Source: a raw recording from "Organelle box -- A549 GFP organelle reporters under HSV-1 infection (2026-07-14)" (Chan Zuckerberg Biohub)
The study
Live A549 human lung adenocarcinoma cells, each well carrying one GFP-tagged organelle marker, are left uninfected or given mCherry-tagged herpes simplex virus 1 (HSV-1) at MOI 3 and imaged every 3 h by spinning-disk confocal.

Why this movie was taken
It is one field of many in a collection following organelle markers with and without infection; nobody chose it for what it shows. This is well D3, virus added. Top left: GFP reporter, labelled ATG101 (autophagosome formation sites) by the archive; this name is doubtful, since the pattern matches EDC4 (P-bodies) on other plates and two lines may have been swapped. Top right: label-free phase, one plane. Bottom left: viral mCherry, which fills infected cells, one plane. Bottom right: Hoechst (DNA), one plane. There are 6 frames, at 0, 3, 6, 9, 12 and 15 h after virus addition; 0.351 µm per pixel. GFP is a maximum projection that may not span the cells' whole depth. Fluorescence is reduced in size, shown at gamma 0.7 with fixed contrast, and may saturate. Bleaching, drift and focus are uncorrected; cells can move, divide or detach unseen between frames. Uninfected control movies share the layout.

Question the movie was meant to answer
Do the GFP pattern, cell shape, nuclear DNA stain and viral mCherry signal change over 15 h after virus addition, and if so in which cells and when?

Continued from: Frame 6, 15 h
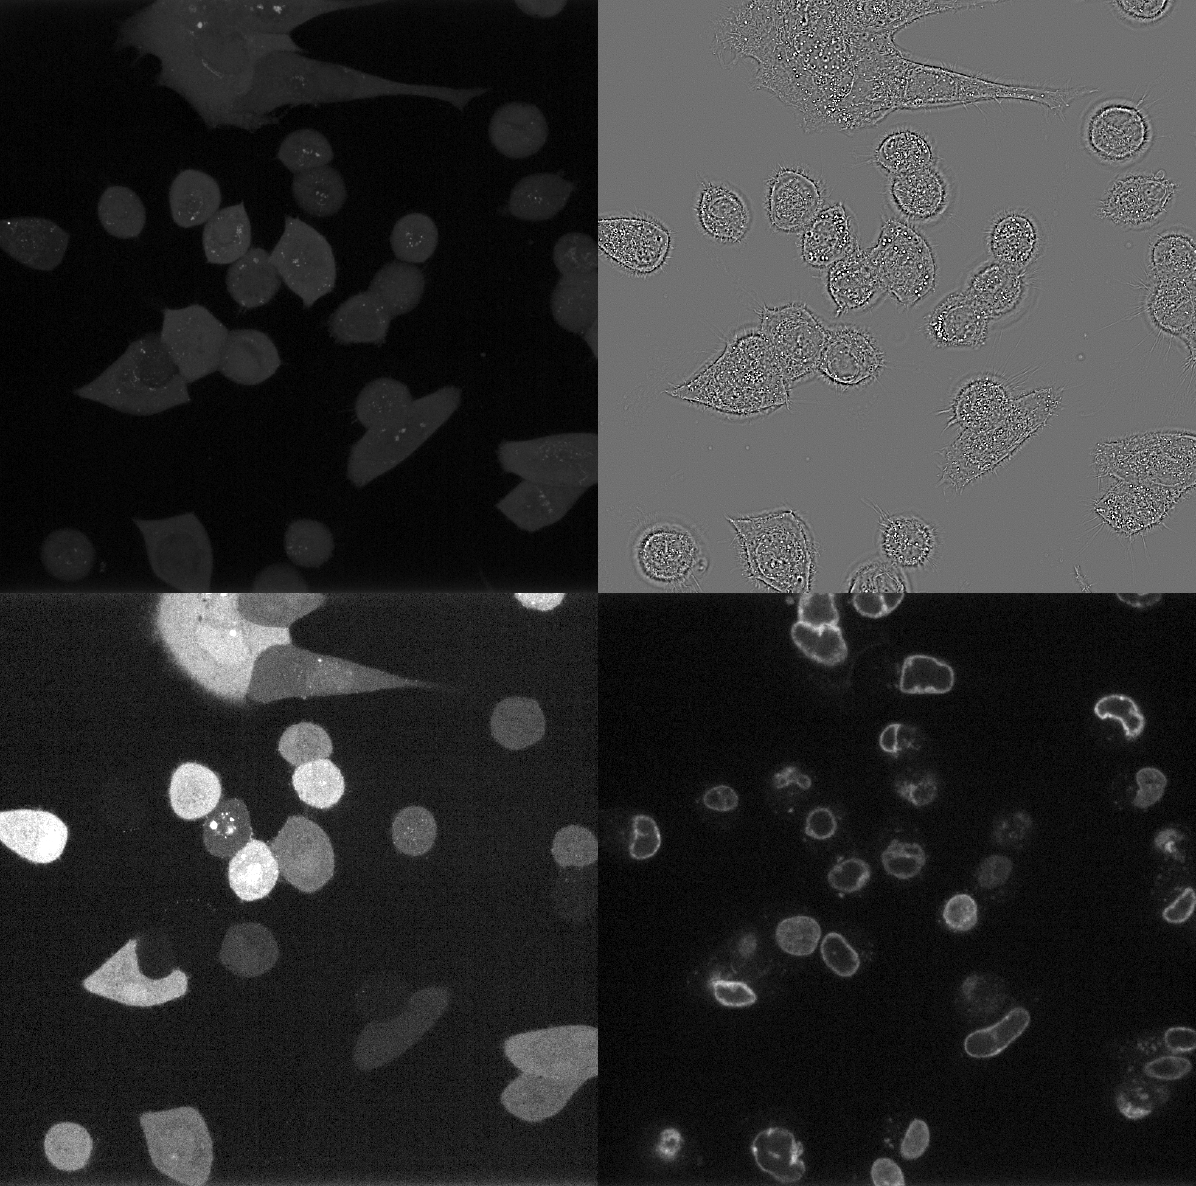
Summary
HSV-1 takes over these A549 cells asynchronously. At 0 and 3 h no cell has detectable mCherry, nuclei keep textured chromatin, and most cells are spread, though some have drawn in by 3 h. Faint mCherry appears in about seven cells at 6 h. Early positives then brighten and others switch on, until roughly two-thirds of visible cells are clearly positive at 15 h. Onset is known to vary by more than 3 h between Vero cells even at MOI 5 (PMC5671993), so late onset could reflect slow primary infection as well as secondary spread.

From 6 h, and widely by 9–12 h, chromatin in many cells becomes a bright rim around a dark interior, a change absent from two uninfected fields. In other HSV-1 infections, growing replication compartments displace host chromatin to the nuclear edge (PMC6832731), which probably explains it, although no compartment is labelled. Nuclear size is less telling: sections shrink and widen as cells contract and respread, even in a negative cell.

Cells retract and round mainly between 3 and 9 h, exposing fine fibres, and the area they cover falls from about 58% to 26% by 15 h. Some respread, and the multinucleate cell contracts at 6 h but then stays flat. GFP dims early in most cells, while puncta persist or become clearer in some positives. No obvious lysis occurs.

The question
Viral mCherry changes clearly, from none at 0–3 h to a bright, uneven signal by 15 h. Nuclear DNA also changes clearly: the 9–15 h frames show rims in most strong positives, while several negative cells keep smooth or textured nuclei. Remodelling can begin while mCherry is barely detectable, as in the multinucleate cell's lower neighbour at 9 h.

Cell shape changes strongly by 9 h. Uninfected cells in the same experiment do the opposite, spreading from about 55% to nearly 90% cover, and two other virus-exposed fields retract in the same way. Retraction therefore goes with virus exposure, but mCherry-negative cells retract too, so it is not confined to cells with detectable expression.

The GFP answer is weakest. Puncta density falls by about half in the first 3 h, but uninfected cells show a similar early fall, so this is not evidence of a viral effect. The diffuse pool then keeps dimming to about half its starting level, whereas it stays near its starting level in the controls. This dimming is similar in positive and negative cells at 15 h, so host shutoff, stress and shape change cannot be separated. Rounding alters projected puncta, and the marker is uncertain.

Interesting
1. A rounded, GFP-dim cell indents the triangular positive cell at 12 h and sits deep in its notch at 15 h. It can be followed back: a dim disc already lies there at 9 h, probably the neighbouring elongated dim cell of 6 h after rounding up, and a blurred nucleus lies within it. It is therefore a whole neighbouring cell rather than a vacuole, and simple overlap is likelier than engulfment. Membrane-labelled z-stacks would test this.

2. The small cell beside the teardrop cell has many mCherry foci at 12 h and fewer, larger ones at 15 h, despite weaker diffuse signal than its strong neighbours. Viral assemblies may coarsen, or the tagged protein may concentrate early. The change is clear, the mechanism uncertain. Rapid z-stacks and staining for ICP8 and capsid would help.

3. Abutting infected cells stay distinct: the multinucleate cell and its lower neighbour keep a sharp mCherry step through 15 h, and a dimmer neighbour is also visible above. This argues fairly strongly against free cytoplasmic mixing, so the extra nuclei, present at 0 h, probably are not virus-induced. Photobleaching across the border would test continuity.

